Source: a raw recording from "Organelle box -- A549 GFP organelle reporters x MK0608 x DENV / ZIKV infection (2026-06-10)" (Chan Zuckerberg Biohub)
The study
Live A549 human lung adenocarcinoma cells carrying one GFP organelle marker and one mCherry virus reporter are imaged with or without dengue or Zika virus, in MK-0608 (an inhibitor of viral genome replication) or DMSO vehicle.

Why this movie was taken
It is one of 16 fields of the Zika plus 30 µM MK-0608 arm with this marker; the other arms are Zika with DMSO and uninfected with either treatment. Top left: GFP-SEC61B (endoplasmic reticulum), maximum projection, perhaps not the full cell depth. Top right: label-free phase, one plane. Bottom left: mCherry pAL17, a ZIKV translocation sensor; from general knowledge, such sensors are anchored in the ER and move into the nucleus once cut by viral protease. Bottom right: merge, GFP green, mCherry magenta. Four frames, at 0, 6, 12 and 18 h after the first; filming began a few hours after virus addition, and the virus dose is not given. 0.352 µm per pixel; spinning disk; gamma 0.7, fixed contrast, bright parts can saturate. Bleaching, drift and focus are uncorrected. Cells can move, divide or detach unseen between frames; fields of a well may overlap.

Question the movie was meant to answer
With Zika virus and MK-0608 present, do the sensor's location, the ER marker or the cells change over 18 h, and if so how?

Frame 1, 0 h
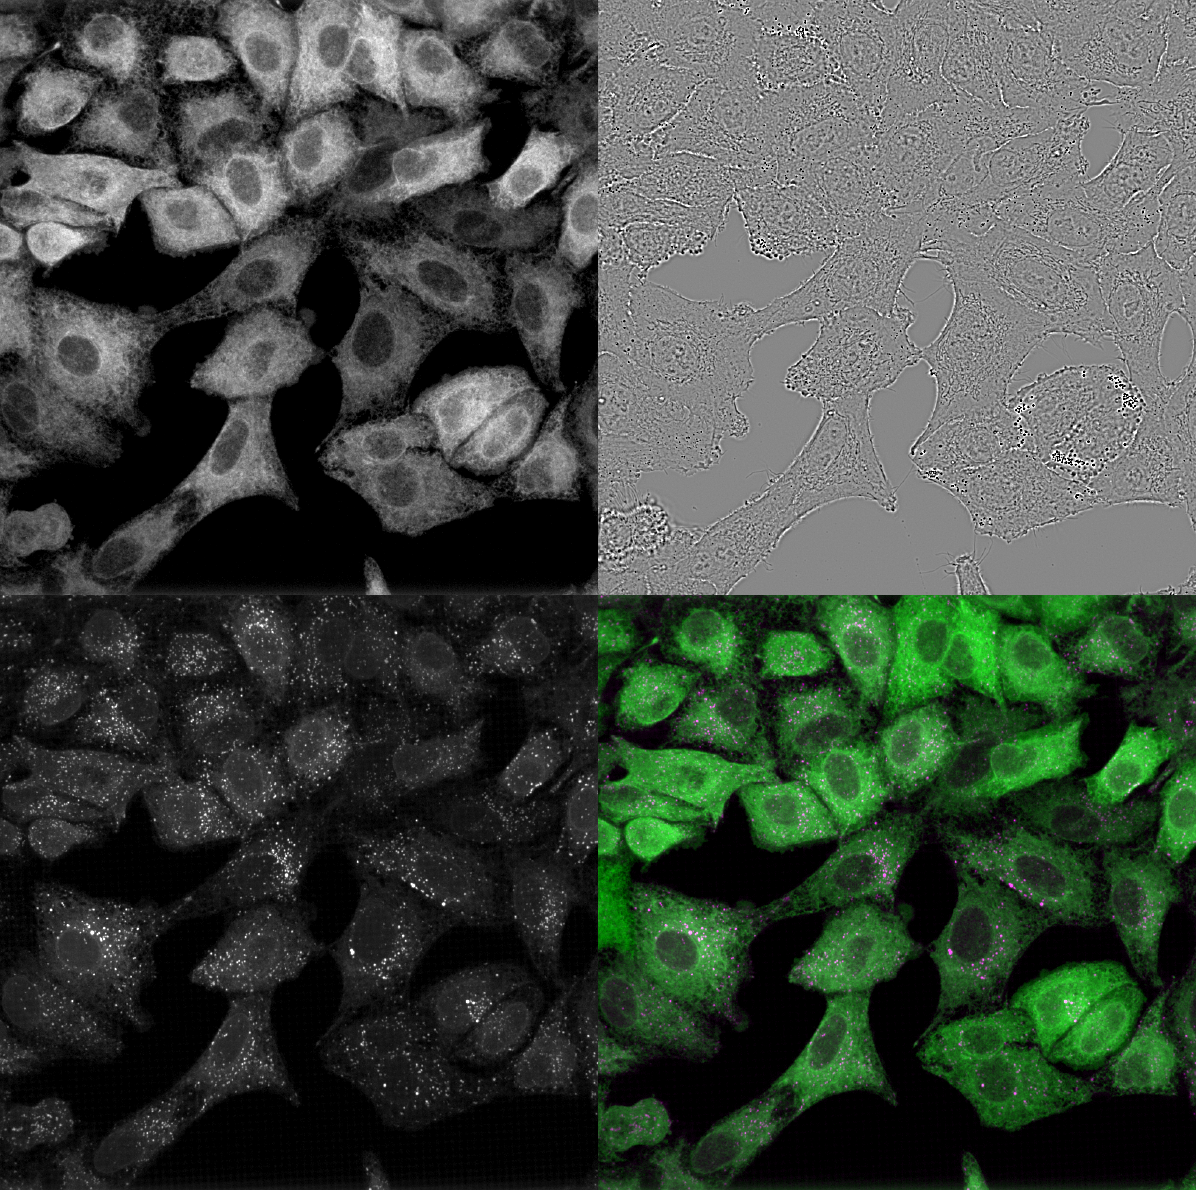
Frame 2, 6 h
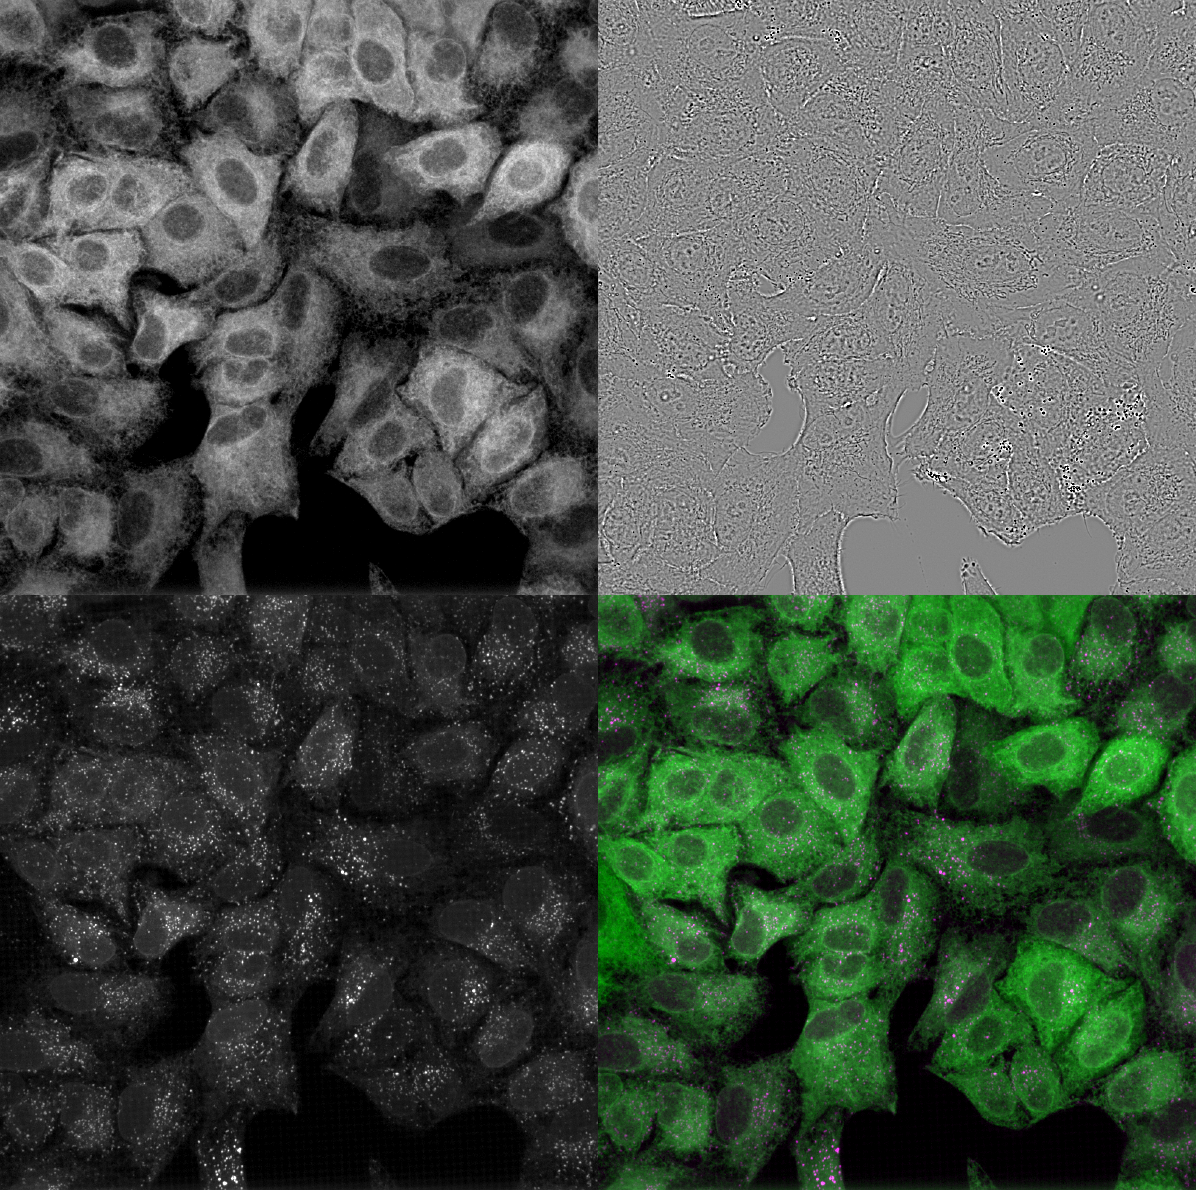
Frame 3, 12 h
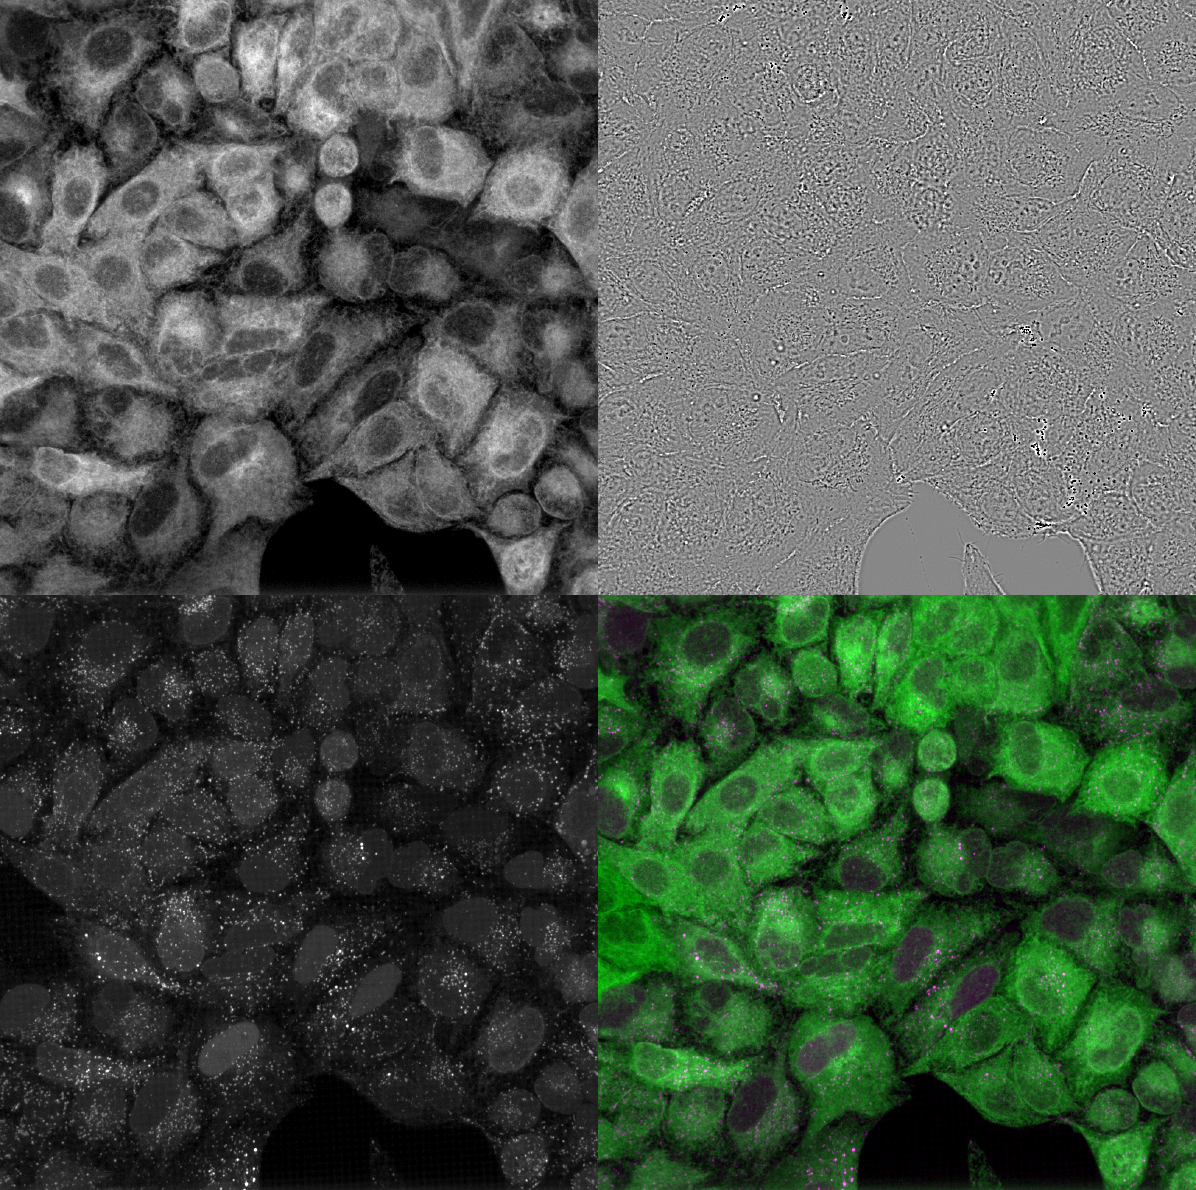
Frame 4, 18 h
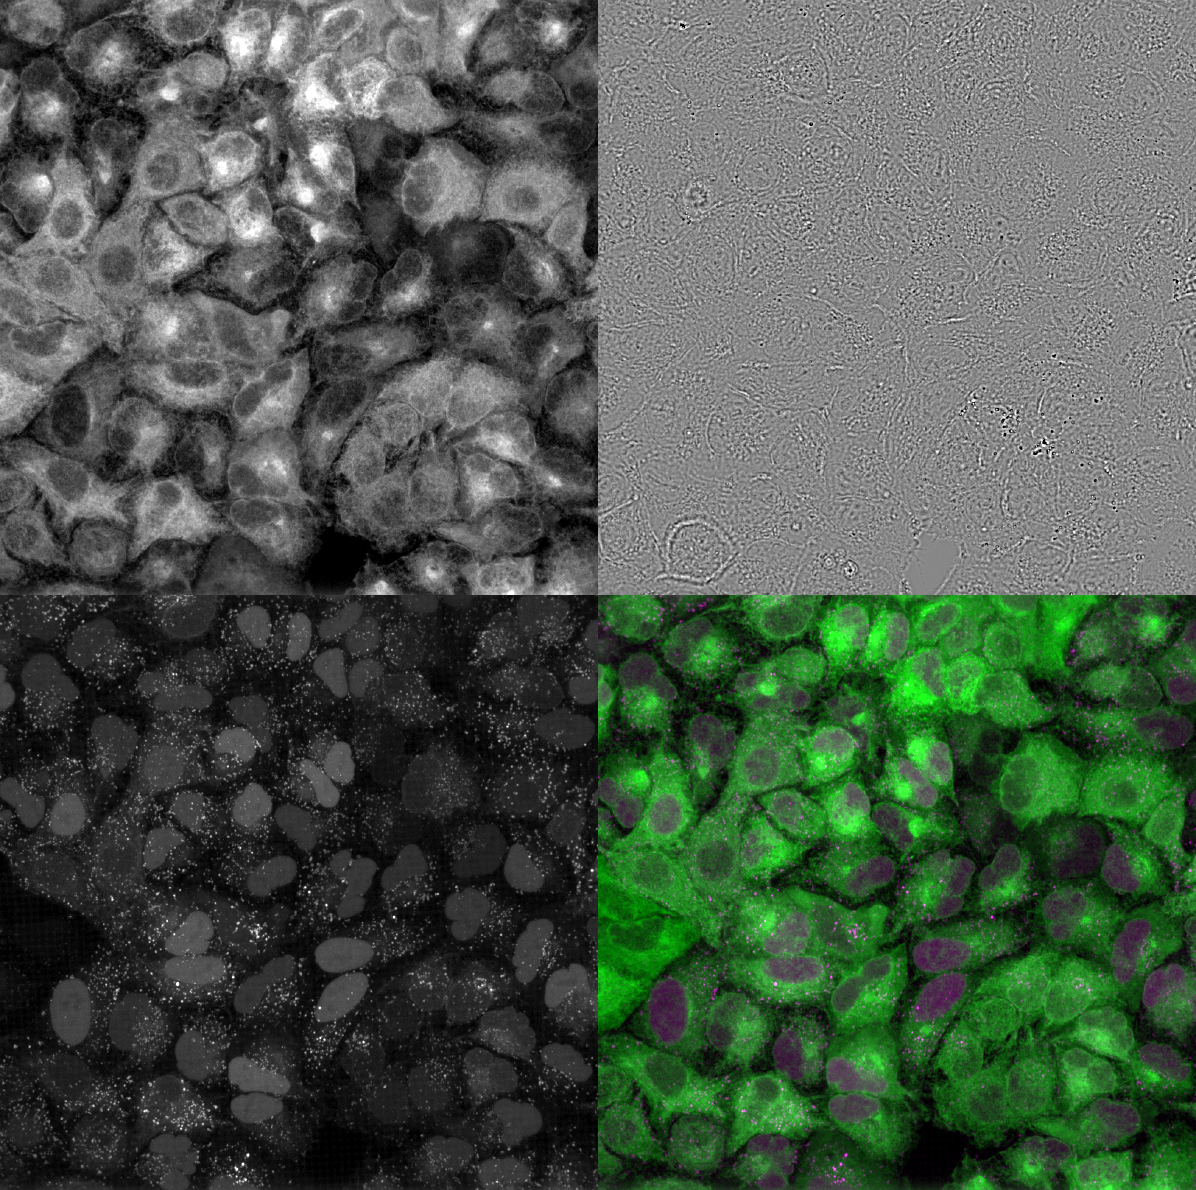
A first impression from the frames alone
Sensor release appears to come before compact ER masses under MK-0608, possibly the reverse of the DMSO infection. Seen: at 12 h about a quarter of nuclei stand out while SEC61B shows only weak bands no commoner than in uninfected wells. At 18 h some strongly filled nuclei, including the large oval one at lower left, still lie in cells without a distinct mass. The earlier notes say that in the DMSO infection ER masses were already common at 6 h, when only some nuclei were filled. Inference: protease made by translating a few genomes could cut the sensor, whereas large ER reorganisation may need genome amplification, so a polymerase inhibitor could separate the two steps and not merely delay both. Different sensor thresholds or expression could also explain it.

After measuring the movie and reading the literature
Zika drug delays both signs, ER perhaps more
With a Zika polymerase inhibitor present, some cells (10 of 83 at 12 h) showed the protease sensor in the nucleus without a clumped ER, but so did 13 of 80 cells without the drug at 6 h; the drug delays both changes, and whether it holds back ER clumping a little more cannot be settled with one well per arm.

Limits first: there is one well per arm, no cell was followed across the 6 h gaps, and no viral protein or RNA was stained. Order is inferred from populations, and the cause is untested.

The sensor reports viral protease by moving from ER to nucleus; SEC61B shows the ER gathering into a mass beside it. The first reader proposed that MK-0608 lets the first happen without the second, reversing the order in DMSO.

The cells described are real. In this field 11/46 marked nuclei are filled at 12 h and 42/54 at 18 h; three of the named nuclei at 12 h lie in cells without a discrete mass. Two other drug fields already show clear masses at 12 h.

Is the order reversed? Counting sensor-only against ER-only cells, drug at 12 h gives 10:13 of 83 and DMSO at 6 h 13:18 of 80; drug at 18 h gives 38:3 of 95 and DMSO at 12 h 18:1 of 74. Matched for stage the balance is similar, and filled nuclei without masses occur in DMSO too. The discordant classes are small and depend on threshold, so this shows no reversal rather than equality.

Delay alone is not the whole account. At 18 h, drug cells are filled nearly as often as DMSO cells at 12 h (74/95 vs 62/74) but less often compact (39/95 vs 45/74), less even than DMSO at 6 h (43/80). At equal sensor, compaction is 8-14% lower, repeated by automated segmentation with a third drug field. In shuffled crops, early masses in unfilled cells were rarer with drug (2/36 vs 12/36, p=0.006); among filled cells the difference was not significant (23/59 vs 35/68, p=0.21).

This lag could come from the well, from older and denser cells, from the maximum projection hiding masses in crowded cells, or from imperfect stage matching. Fields within an arm differ by similar amounts (x0.93, x1.08). Even if real, it need not mean two steps: nuclear mCherry accumulates, so slow protein build-up could let it run ahead (inference).

The nearest paper opened, PMC9640912, shows nuclear reporter and ER intensity rising together in dengue. PMC10754076 shows Zika non-structural proteins alone clustering the ER. Partial escape at 30 uM is plausible from Vero data (PMC4862633). What remains new is only the comparison with a polymerase inhibitor. No paper accompanies the record. Replicate wells, frequent single-cell imaging, NS3 and dsRNA staining, and a dose series would decide it.

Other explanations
1. Two separable steps: protease from few genomes cuts the sensor, ER masses need genome amplification (first reader). For: compact 39/95 at drug 18 h though 74/95 filled; early masses 2/36 vs 12/36. Against: stage-matched order not reversed; sensor filling itself delayed; masses form by 18 h (16/34 filled drug cells, blind); NS proteins alone cluster the ER (PMC10754076, PMC6714791). About 15%.

2. Well, density or age difference: drug cells at matched stage are 6 h older and denser, and SEC61B level varies greatly between cells. For: one well per arm; within-arm differences x0.93 and x1.08. Against: 4/4 field pairs in one direction. About 40% as source of the ER lag.

3. Measurement. The GFP maximum projection can flatten or hide a mass in rounded, crowded cells and can stack ER over the nucleus, so projection could produce part of the lag. Display gamma was inverted. GFP saturation is commoner in DMSO in the early pair (17/15/50% of cells by N/C bin vs 2/0/0%), which would hide, not create, lower drug compaction; it is mixed in the late pair (8/21/15% vs 10/0/22%). Four excerpted times cannot show order within a cell. About 20% as source of the lag.

4. Reporter threshold: low-sensor cells never look filled, giving an apparent 'ER first' class. Fits both arms; cannot alone explain a drug difference.

5. Drug effect on ER without virus: 0/12 blind masses in the uninfected drug field. Under 5%.

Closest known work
Nearest opened: PMC9640912 (FlavER, DENV, U2OS). Same: ER-anchored, protease-released nuclear reporter with an ER marker in live single cells; nuclear reporter and perinuclear ER intensity correlate strongly (text on Fig 8B); translocation from ~8 h, half-maximum ~14 h. Differs: DENV, ER intensity rather than SEC61B compaction, no polymerase inhibitor in the passages read. Left as new: only the comparison of the joint sensor-ER relation with and without a polymerase inhibitor, here in Zika.

PMC10754076 (opened; ZIKV, HeLa): perinuclear ER clusters rise in step with viral RNA from 16 h; NS1-5 or NS1-4B alone drive clustering. No protease sensor or polymerase inhibitor in the passages read.

PMC6714791 (opened; TBEV): NS proteins without RNA replication give replication-compartment-like membranes. No sensor.

PMC4862633 (opened): 7DMA (MK-0608) against ZIKV in Vero; EC50 1.3-20 uM by assay; 1.7 log10 reduction at 22 uM, 3.9 log10 at >=45 uM, but antigen almost completely blocked at 11 uM. Residual replication at 30 uM is plausible, not shown for A549.

Not opened, abstracts only: PMC7708840 (central tubular ER matrix in ZIKV), PMC11271582 and PMC6508626 (DENV replication organelles).

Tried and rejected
Two automatic segmentations: the first missed low-contrast nuclei but was kept as a cross-check; the second over-segmented and was dropped. Hand-marked nuclei in 9 frames were used. Drug 18 h against DMSO 6 h gives p=3e-6; it is reported but not used to claim reversal, because filling stages differ (74/95 vs 38/80). My earlier statement that saturation would always act against the offset is withdrawn for the late pair. Blind scoring was by one scorer, once, and crops sometimes include neighbours. Single-cell tracking was not attempted. The uninfected control is 12 marked cells of one field.

